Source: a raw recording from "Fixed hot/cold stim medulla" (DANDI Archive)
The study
The authors image live larval zebrafish while the water flowing past them is warmed and cooled, and ask how neurons of the medulla represent hot and cold. Optical planes are recorded one after another, each during its own run of the temperature sequence.

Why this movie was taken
It is one plane (index 6) of fish 95, 6 days post fertilisation, nac -/-; Elavl3-H2B:GCaMP6s, and was not chosen for what it shows. The indicator sits in neuronal nuclei; each small spot is a nucleus, brighter when its neuron is active. One grey panel, aimed at the medulla; neighbouring regions may be included. 171 frames, each a 6.3 s average, 0-1068 s; pixels 0.893 µm. Brief events are blurred by averaging. No motion or bleaching correction; focus can drift; contrast is fixed; the view may be rotated or mirrored. Approximate temperatures: 24.7 °C at start; cooling to 18.6 (32-78 s); stepwise warming with partial coolings to about 33.8 (78-227 s); about 32.3 (254-320 s); cooling to 18.4 (320-416 s); warming from 500 s to 24.9 and from 628 s to 32.6; cooling from 733 s, to 18.4 by 923 s; warming to 28.7 (972-1013 s); cooling to 25.3 (1024-1052 s); warming to 29.3 at the end.

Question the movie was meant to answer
Does nuclear fluorescence change with water temperature, and if so where, when and in which direction?

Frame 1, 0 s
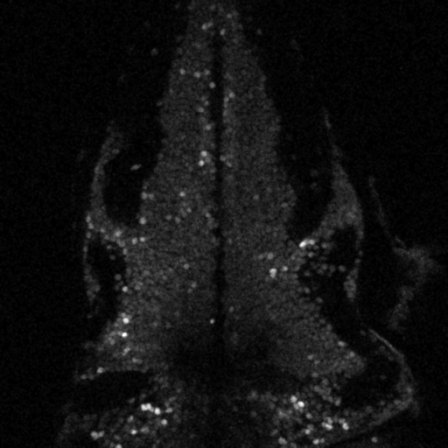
The hindbrain of a 6-day larva is seen here as two halves flanking a dark midline and narrowing toward what is probably the spinal cord; the broad end, with a separate group of bright nuclei beyond it, is then probably rostral. The thin-walled dark spaces alongside are probably the ears and surrounding head tissue, and the loosely spaced nuclei beside the hindbrain may belong to a cranial ganglion.

From other work, trigeminal and spinal somatosensory neurons detect skin temperature and pass it to hindbrain circuits, where some neurons follow warmth, others cooling, and others the rate of change; these signals help to adjust swimming. When a neuron fires, calcium enters and spreads into its nucleus, where H2B:GCaMP6s brightens and then fades over seconds. The coming cooling and warming will test which neurons respond, and whether to level or change. Because temperature can alter the indicator itself, selective or opposite changes would be stronger evidence than a uniform shift.

At about 24.7 °C, before cooling, most medullary nuclei are dim, consistent with low calcium. Scattered nuclei near the midline and lateral edges, and more at the rostral end, are bright. They may be tonically active or simply express more indicator; one frame cannot separate these, nor show any temperature response.

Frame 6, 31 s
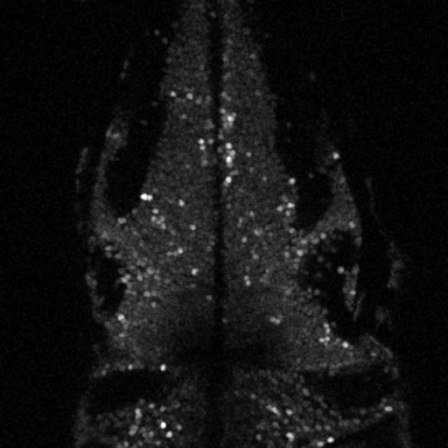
The medulla is still at about 24.7 °C, so this interval shows its baseline, and the nuclei that brightened were not responding to the cooling about to begin. Nuclei lining both sides of the midline in the caudal half became brighter from 6 s, more strongly on one side by 19-31 s. A pair at the lateral edge beside the probable ear, dim at 0 s, was bright by 13 s and stayed so. By 25-31 s a patch in the lateral rostral hindbrain on one side, and a small cluster at the opposite rostral edge, were also faintly bright, with more scattered nuclei on both sides.

Sustained firing could do this, perhaps spontaneous or a response to the start of laser scanning. But the ear walls, the lateral tissue and the rostral border also changed shape, mostly by 13-19 s, so the focal plane probably shifted and brought different neurons into view. The lateral pair kept its place, making activation plausible there but not proven. The changing set of bright nuclei also means those seen at 0 s cannot be assumed tonically active. Cooling responses must be judged against this unsettled baseline, in which the rostral patch and cluster are already partly lit.

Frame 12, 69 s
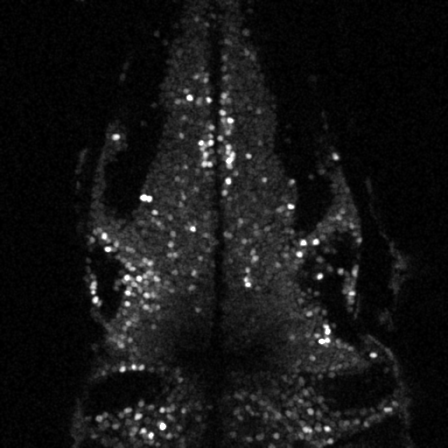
Cooling, now most of the way to 18.6 °C, coincides with a selective rise in nuclear calcium. From about 44 s, nuclei in the lateral rostral hindbrain, some already faintly lit before cooling, brightened progressively and formed a dense cluster on one side, while fewer did so on the other side. Nuclei along the tissue bordering both lateral cavities also brightened, including one or more in the possible ganglion. The midline group, earlier stronger on one side, became nearly bilateral. A pair near the midline on the opposite side from the dense cluster joined only at 63 s.

Other nuclei dimmed, including a medial one that faded after 57 s, while the background stayed similar. These opposite changes argue against cold simply altering the indicator everywhere. The head outlines are steadier than before, though small focal shifts could still swap nuclei.

Cold-sensitive inputs probably excite some of these cells, but falling temperature, low temperature and swimming cannot yet be separated. The lateral pair beside the probable ear was bright beforehand, so cooling did not start its signal, and in the rostral patch cooling strengthened a signal that had partly begun.

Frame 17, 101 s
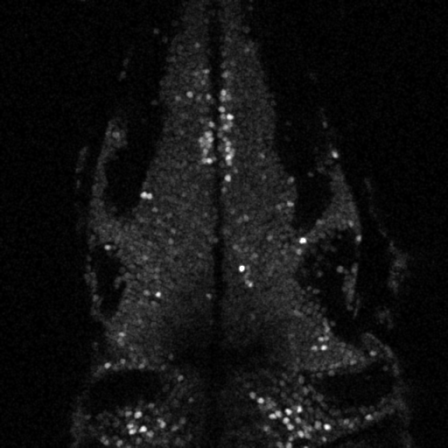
Cooling ends and warming begins, and the cold-associated population switches off. The dense lateral rostral cluster peaks at about 75 s, near the coldest point, weakens from 82 s and is almost gone by 101 s. Nuclei bordering the lateral cavities and in the possible ganglion follow a similar course. The water is probably still below 24.7 °C, so this early loss favours sensitivity to falling temperature, or an adapting cold response, over simple reporting of cold; the exact temperature reached is uncertain.

The midline groups brighten on both sides until about 82-88 s, then dim more slowly, and the lateral pair by the probable ear also fades. A few nuclei do the opposite: one just caudal to the near-midline pair brightens from 88 s and stays bright as the pair fades, and some rostral nuclei on that side are brighter at 101 s. These are candidates for warming-driven activity, though one trial cannot show it. Slight tissue movement and warming's effect on the indicator may add to the broad dimming, but not easily to these opposite changes.

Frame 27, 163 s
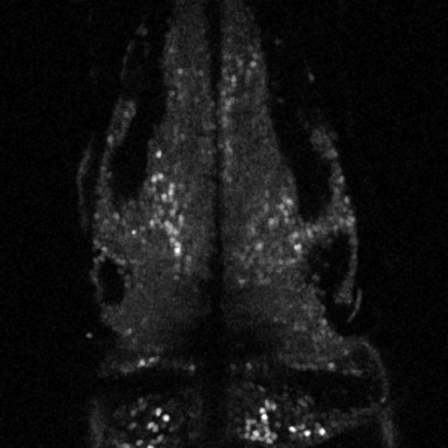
Activity appears to shift from the caudal midline groups to bilateral lateral hindbrain groups near the probable ears, but this begins before any real heat. Lateral nuclei on both sides are visible by 119 s and stand out at 126-144 s, while the water drifts slightly down from about 25 to 24 °C before warming resumes at 137 s. They weaken at 151 s although the water is then warming, so rising temperature did not start their signal; tonic activity near 24-25 °C fits better, with small focal shifts perhaps adding to the changes. By 157-163 s, as the water nears 30.7 °C, they are brighter than before, and on one side they form a dense oblique column, so heat may add to their activity.

Two bursts, at 113 s (mainly on one side) and 163 s, coincide with changed head outlines and, at 163 s, smeared nuclei. The first comes about 8 s after a warming step ended and the second near the end of the next one. The larva probably moved, so these bursts could reflect motor activity, arousal or newly exposed cells as well as warmth.

The near-midline nucleus that brightened during rewarming is lost around the 113 s shift, as is the lateral pair, so its warming response remains unconfirmed. The midline group persists, dimmer, mainly on one side.

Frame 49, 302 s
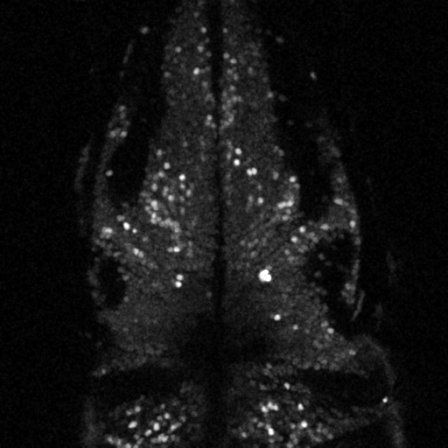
The bilateral lateral hindbrain groups follow the heat steps loosely. They are strong at 170 s, just after the movement burst at about 30.7 °C, weaker at 176-195 s as the water cools to 28.7 °C, and build again during the final warming. They peak at 232-245 s, around and after the 33.8 °C peak, and are weaker by 276-302 s although the water stays near 32.3 °C. This would fit neurons driven by heat that then adapt, or that respond partly to the rise itself. The oblique column seen at 163 s persists, so that burst was not only movement.

A second, slower pattern appears more rostrally. On the side opposite that column, a compact group of nuclei is faint at 170-188 s, clear by 201 s and very bright through 302 s. The same few nuclei can be followed as they brighten, so their calcium probably did rise. The group is a candidate for sustained hot activity, perhaps slowly accumulating calcium. A dimmer pair at the matching position across the midline is clear by 276 s, as are several medial nuclei farther caudal.

Between 258 and 276 s new rows of nuclei appear and the tissue outlines change, so focal drift may explain some late gains and lateral losses. The compact group's earlier rise is better supported, but needs cooling to test it.

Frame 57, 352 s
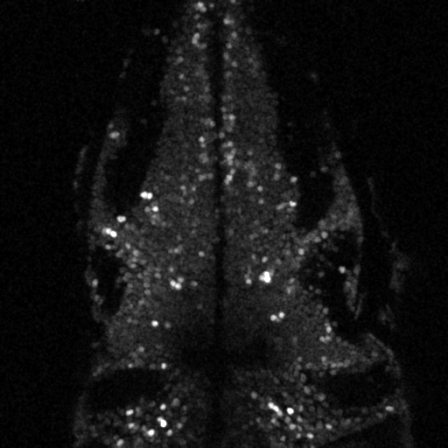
As the water begins to cool from about 32 °C, the lateral part of the hot-period population starts to weaken. The bilateral lateral groups near the probable ears dim modestly by 327-333 s, more clearly on one side, while the tissue outlines stay fairly steady, so their calcium probably fell as warm drive was withdrawn. Over the same frames a few nuclei beside the midline brighten, mainly on one side. The plane still differs from the one seen in the first cooling, and drift is gradually bringing a midline set like that one into view, so this gain cannot be assigned to falling temperature.

Between 333 and 352 s the focal plane moves further: outlines change and new nuclei appear, including a bright lateral pair beside one probable ear. This pair, and the sharp loss of the remaining lateral nuclei, therefore cannot be attributed to cooling. The compact rostral group remains bright at 352 s, when the water is probably near 27-28 °C, so early cooling has not switched it off; slow calcium clearance or temperature-independent activity could explain this.

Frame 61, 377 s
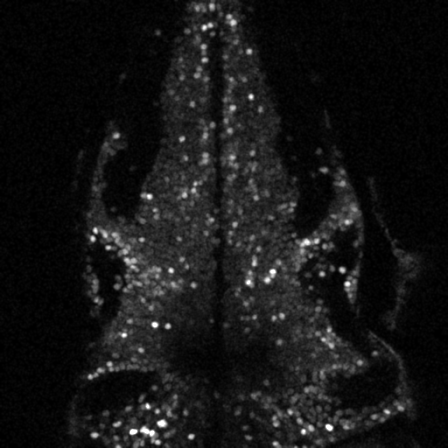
Continued cooling brings back activity in the lateral rostral hindbrain and cavity-bordering tissue that brightened during the first cooling. Nuclei there brighten progressively from 364 to 377 s, forming a dense patch on the side opposite the compact hot-period group. Nuclei bordering both lateral cavities, including some in the possible ganglion, also rise. The regional repeat strengthens the case for cold-related input, although the same cells cannot be confirmed. If cooling is roughly steady, the water is only near the starting temperature, favouring falling temperature over extreme cold as the drive.

The compact group weakens and its bright core separates into individual nuclei, while the matching pair across the midline fades more clearly. This fits delayed loss of hot-period activity, with slow nuclear calcium clearance. However, changing outlines and many newly visible nuclei indicate focal drift, especially from 358 to 364 s, so some gains and losses are probably cells crossing the plane. The recently bright midline row also dims, but drift leaves its cause uncertain.

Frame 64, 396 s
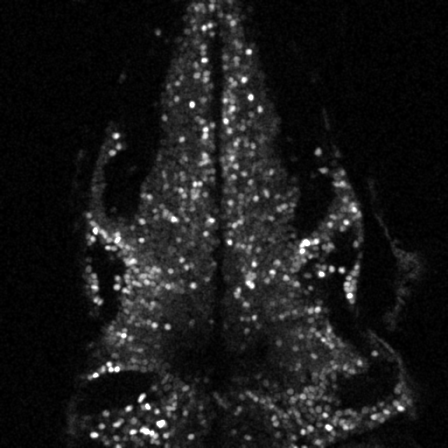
Deeper cooling now recruits neurons across much of the medulla, beyond the lateral rostral patch. Nuclei along both sides of the midline brighten step by step from 383 to 396 s, as do more scattered ones and a short oblique row medial to one probable ear. The lateral rostral patch, the cavity borders and the possible ganglion also strengthen. Because the main outlines stay steady, most of this is probably rising calcium, and the midline rise repeats that of the first cooling.

Some nuclei do the opposite: the lateral pair by that ear, two rostral nuclei on the same side and parts of the compact hot-period group dim. Cold acting on the indicator alone would not easily do both.

If cooling is steady, the water is near 21 °C. The growing recruitment could reflect colder water, prolonged cooling input or slow nuclear calcium accumulation, so falling temperature alone is less favoured than I suggested. A transverse rostral row clear only at 396 s may be a small focal change.

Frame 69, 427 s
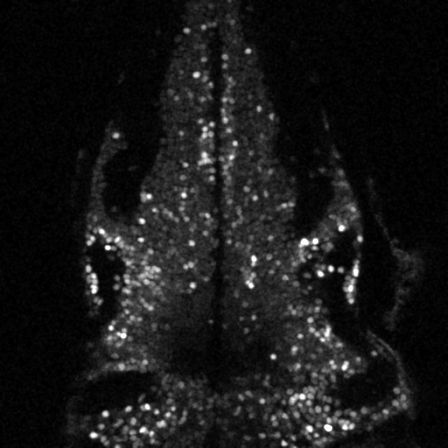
Widespread medullary activity peaks as cooling finishes, then falls away while the water stays cold. Nuclei on both sides of the midline brighten further to 402-408 s, then dim stepwise from 415 to 427 s to about half, leaving mostly narrow rows beside the midline. With the water held near 18.4 °C, cold alone does not sustain this response, so many of these neurons probably follow falling temperature or adapt quickly. Swimming or arousal that has subsided is another possibility.

The lateral rostral hindbrain and parts of the cavity borders stay bright, and more nuclei stand out on the side opposite the dense patch, making activity there more bilateral. These cells may signal cold itself or adapt more slowly, which weakens my earlier case for falling temperature as their main drive.

A few bright nuclei are exchanged between 408 and 415 s, but the head outlines barely change and most caudal nuclei fade in place, so the decline is mainly a real loss of calcium. Only about 11 s of the cold hold has elapsed.

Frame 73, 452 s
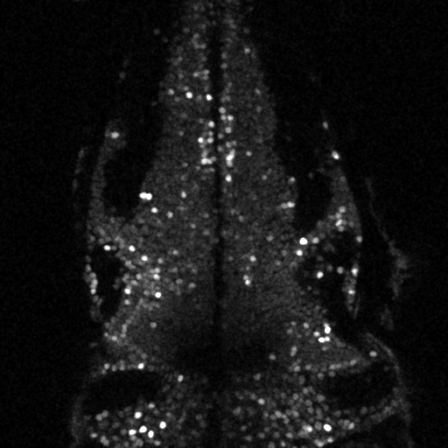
With the water held near 18.4 °C, activity keeps thinning across the medial medulla and now along the cavity borders, while the lateral rostral hindbrain largely holds. Scattered medial nuclei dim further from 433 to 452 s, and nuclei bordering both cavities, including the possible ganglion, lose much of their signal. In the dense lateral rostral patch about as many nuclei are bright at 452 s as at 433 s: some that led at 421 s fade, others stay nearly constant. So cells of the same region differ in how fast they adapt to steady cold, and some may signal cold itself.

A small lateral rostral cluster on the side opposite the dense patch stays bright or strengthens, making these nuclei the clearest candidates for sustained cold activity. Caudal midline nuclei also brighten again on both sides by 446-452 s, as does the lateral pair beside one probable ear that dimmed during cooling. Spontaneous or motor-related firing could explain this without any temperature change.

However, the rostral lateral tissue changes texture and a new border row emerges, so gradual focal drift probably contributes to both losses and gains.

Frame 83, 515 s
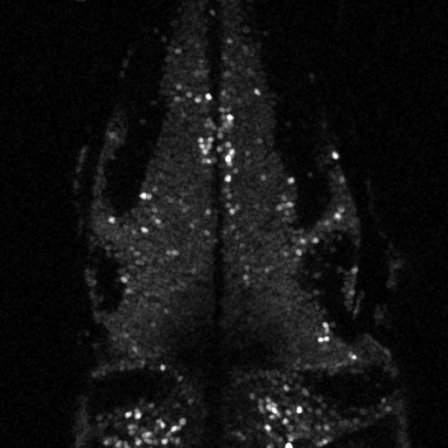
The lateral rostral hindbrain loses its activity late in the cold hold, and early warming brings no clear new population. Many nuclei in the dense patch stay bright until 471 s, weaken by 496 s and almost vanish by 515 s. Nuclei along the cavity borders and in the possible ganglion also fade. Most of this precedes warming at 500 s, supporting slow adaptation to cold. The last dimming, from 503 to 515 s, could be withdrawal of cold drive or the same decay continuing.

Midline nuclei stay bright on both sides through the hold and into warming, so their present activity does not need falling temperature. The small lateral rostral cluster opposite the dense patch also persists, dimming only slightly by 515 s, making sustained cold activity plausible, but the water is probably still cold. A few nuclei beside one probable ear stand out from 484 s, before warming.

Outlines and bright nuclei change modestly between 471 and 484 s, so a small focal shift probably explains some losses and gains.

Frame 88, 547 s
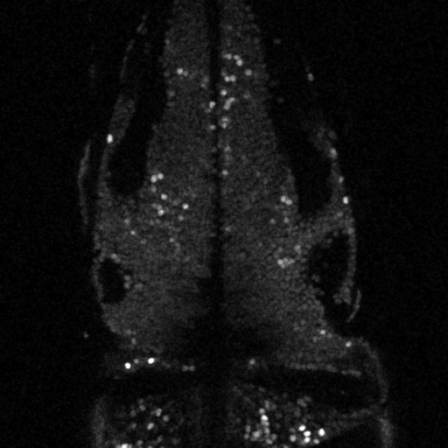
Warming appears to quiet neurons that stayed active through the cold hold. Between 515 and 528 s the small lateral rostral cluster fades almost completely and midline nuclei on both sides dim step by step. For the lateral cluster, this off-response adds to the case for sustained cold activity, with nuclear calcium clearing as cold drive is withdrawn. The case is limited, because the lateral pair beside one probable ear, bright through both baseline and cold, dims over the same frames, if less at first, so slow drift already contributes. The midline loss is harder still to read, because those neurons also brightened without temperature change.

From 534 s, nuclei of the lateral hindbrain near the probable ears stand out: an oblique group on one side by 540 s and, less strikingly, a pair on the other. They resemble the groups active at mild and warm temperatures earlier, so they may be returning to that activity. However, the cavities and rostral border change shape sharply from 534 to 547 s, indicating focal drift. The new lateral nuclei, those appearing farther caudally along the midline, and the final midline losses could all be cells crossing the plane.

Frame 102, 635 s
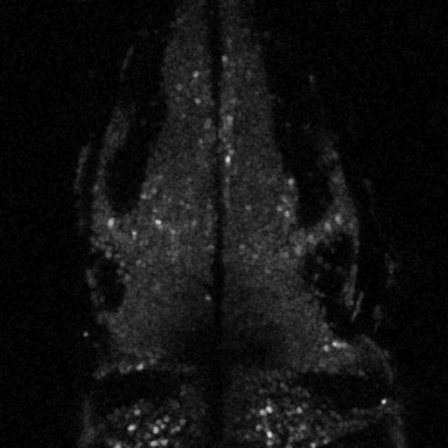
Neurons of the lateral hindbrain beside the probable ears stay active on both sides well after the earlier warming, with no clear new temperature-linked population before the next warming. The oblique group and its smaller counterpart across the midline last through 603 s. Some nuclei change at 559 s, but a similar arrangement is back at 578 s, as if the plane briefly shifted. If the water had settled near 24.9 °C by then, this persistence weakens my suggestion that they respond mainly to rising temperature; tonic or mild-warmth activity fits better. Caudal midline nuclei also remain bright, mainly on one side, again without falling temperature.

By 622 s the oblique group is weaker, before warming resumes at 628 s. At 635 s it is nearly gone while part of its counterpart remains, and tissue bordering both cavities brightens. But nuclei are smeared and the outlines have changed, so the larva probably moved or the plane shifted. Neither change can yet be assigned to warming, only about 7 s old.

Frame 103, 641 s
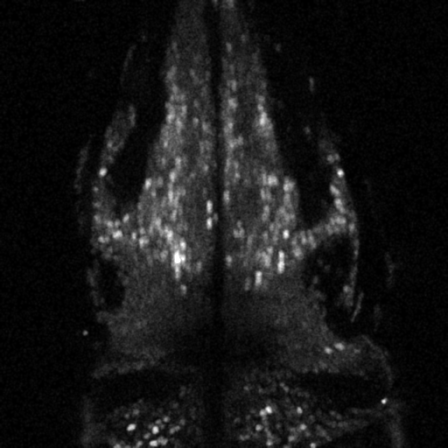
A sudden burst of activity recruits much of the medulla on both sides, about 13 s after warming resumed. Within one 6 s average, nuclei brighten in lateral columns along the hindbrain, in dense clusters medial to the probable ears, beside the midline, and along the cavity borders, including the possible ganglion. The most rostral hindbrain and the bright group beyond it do not join, so warmth altering the indicator everywhere is unlikely.

Many hindbrain nuclei are stretched or doubled along the body axis, while those beyond the rostral border stay sharp and in place. The larva probably made a strong swimming attempt that moved the hindbrain more than the front of the head. The medulla as a whole gives its strongest signal of the recording so far, about 60% above the previous frame, which blurring or exchanging cells would not easily produce, so much of the burst is probably real firing, whether motor, arousal or heat-driven. It resembles the burst at 163 s, late in a warming step, and the weaker one at 113 s, about 8 s after a step had ended. Warming may provoke such movements, but three events cannot establish that. Which nuclei outlast the movement will help separate warmth from motor activity.

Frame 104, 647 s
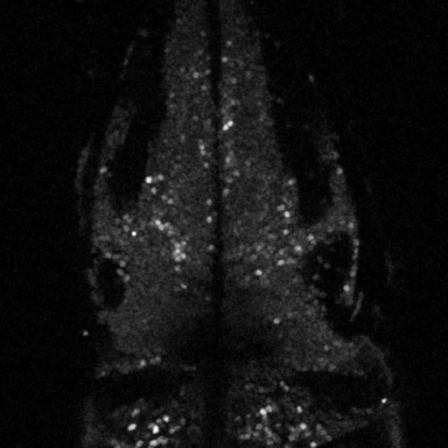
The medulla-wide burst collapses within one 6 s average while the water is still warming, leaving smaller lateral groups on both sides. The long lateral columns, caudal lateral-edge nuclei and most activity along the cavity borders and in the possible ganglion are gone, so warmth alone did not sustain them. Because the total medullary signal rose and fell by more than half, brief firing tied to the movement or arousal probably made most of the burst, its calcium clearing over seconds; cells carried through the focal plane as the larva moved may account for part of the sudden loss.

Hindbrain nuclei are round again, so the strong movement has probably ended. A compact cluster and oblique row medial to one probable ear, with scattered partners across the midline, outlast it. They resemble the groups active in earlier warming and are the better candidates for warm-driven activity, although residual calcium could also explain them so soon.

A bright pair beside the caudal midline and a row at the rostral border newly stand out, but the tissue outlines also changed, so the plane may have settled at another depth.

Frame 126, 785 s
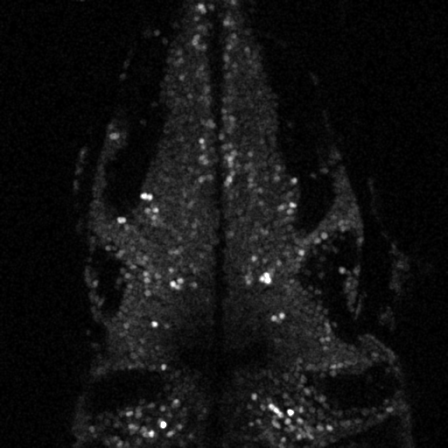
Renewed warming again recruits the bilateral lateral hindbrain groups beside the probable ears. They strengthen well after the movement burst, peaking near 666 s as the water reaches about 32.6 °C, so residual calcium no longer explains them. They stay bright to about 716 s but decline gradually, and are weaker by 722-728 s, before cooling begins at 733 s, which points to adaptation or slow drift. They fall further through 741-785 s, where withdrawal of warm drive could add to the loss.

The compact rostral group repeats its delayed response: faint at 672 s, bright by 691 s, some 30 s after the heat plateau began, and strong through 760 s, with its partners across the midline clear by 741 s. Tissue outlines at 691 s match those at 546 and 584 s, when the water was near 25 °C and the group was absent, so heat rather than the plane alone accounts for it. This second trial supports hot-related activity that builds slowly and outlasts early cooling, either through circuit persistence or slow nuclear calcium clearance.

By 785 s most lateral groups are gone, while midline nuclei are visible on both sides and the pair beside one probable ear stands out. Outlines also changed, as when a similar pair emerged during the previous cooling, so temperature-linked focal drift may contribute to these changes.

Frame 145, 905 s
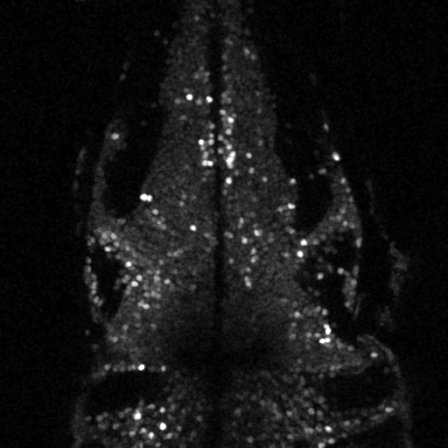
The hot-to-cold switch repeats, but in two stages, because the water cools to about 25 °C by 810 s, stays near 24-25 °C for a minute and cools again from 870 s. The compact rostral group and its partners across the midline fade stepwise from 804 s and are almost gone by 886 s. This decline, mostly at 24-25 °C, seems too slow for calcium clearance alone, favouring activity that outlasts warmth.

The cold-associated neurons stay near their baseline level through the pause, then rise as cooling resumes. Nuclei in the lateral rostral hindbrain gain from about 867-880 s, including the small cluster opposite the dense patch, and the cavity borders follow. Midline groups on both sides, and scattered medial nuclei, brighten strongly by 886-905 s, when the water is probably near 20-23 °C. The fall from 32 to 25 °C had not visibly recruited the dense patch, so falling temperature alone is not enough; a threshold near or below 24-25 °C fits, although renewed cooling there may also be needed.

Outlines are fairly steady from 842 s, supporting real activation, although a rostral border row again emerges, possibly through slight drift. The pair beside one probable ear stays bright, so its earlier dimming was not a consistent cold response.

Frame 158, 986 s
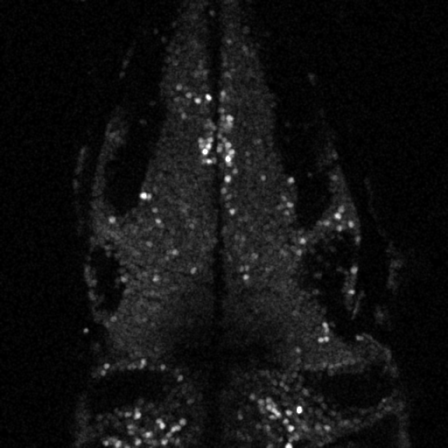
The medulla sustains its cold-associated activity through most of this cold hold, then loses it as warming begins. Nuclei of the lateral rostral hindbrain, cavity borders, possible ganglion and much of the medial medulla brighten to about 930-936 s, just after the water reaches 18.4 °C. They dim somewhat at 948 s and recover at 961 s, notably in the lateral patch, while temperature and outlines stay steady, so an internal fluctuation such as arousal or motor drive may be superimposed. Falling temperature is not needed to maintain them. The scattered medial response had halved within about 20 s of its peak in the previous cold hold, so its adaptation varies between trials.

The dense lateral patch and border nuclei are weaker at 974 s, about when warming starts, and most scattered nuclei are gone by 986 s. Withdrawal of cold drive, perhaps on top of adaptation, would fit. However, the rostral bright group is rearranged and the cavity outlines change by 986 s, so focal drift probably exaggerates the loss.

Caudal midline nuclei and the lateral pair stay bright, again poorly tied to temperature. The small lateral rostral cluster dims but persists, so its off-response is incomplete so far. No clear warming population has emerged.

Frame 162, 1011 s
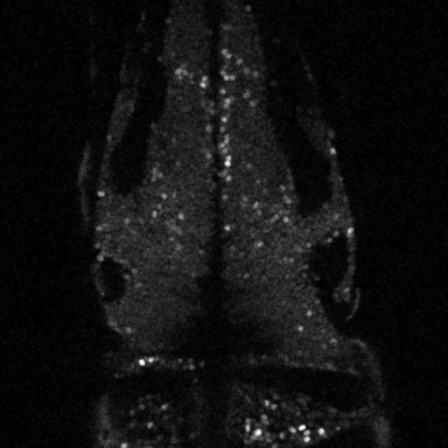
Warming produces a brief, broad rise in medullary activity, then leaves modest bilateral groups in the lateral hindbrain. At 993 s, about 20 s into warming, many nuclei brighten faintly on both sides and three stand out in an oblique row on one side. Most of this fades by 1005 s. Some midline nuclei are stretched at 993 s, so the larva probably moved. This resembles a weaker version of the earlier bursts during warming, and could combine motor activity, warm drive and cells crossing the plane.

By 1005-1011 s, scattered nuclei medial to both probable ears are visible, in the region active during earlier warming. That regional repeat fits warm-related input, but the cavities and rostral border change steadily from 999 s, so drift may have revealed them.

The small lateral rostral cluster is largely lost by 993 s, before most of that drift, again consistent with withdrawal of cold drive, though movement weakens the inference. The caudal midline clusters dim by 1005 s, and the narrower row seen at 1011 s may be different cells.

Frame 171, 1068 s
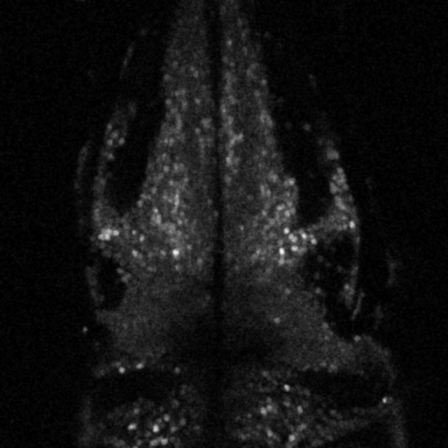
A second burst sweeps much of the medulla at 1068 s, about 16 s after the final warming began. Lateral columns, clusters medial to both probable ears, the cavity borders and the possible ganglion brighten, while most of the rostral hindbrain stays dim. Smeared nuclei and changed outlines suggest another strong movement, which also exposed new cells. Similar delays at 641 and 993 s make it more likely that warming onset provokes motor activity or arousal, but no later frame shows which cells outlast this burst.

Before it, the bilateral lateral groups were clearest at 1043-1049 s, during cooling from 28.7 to 25.3 °C. They look much as they did at 571-578 s in a closely matching plane near 25 °C. Rising temperature therefore cannot fully explain them; tonic or mild-warmth activity fits better, though some slow drift continued. The dense lateral rostral patch stayed dim during this cooling, but the plane is now far from the one in which its nuclei were seen, so this says little about their threshold. Caudal midline nuclei persisted until 1049 s, then dimmed as the plane probably shifted.

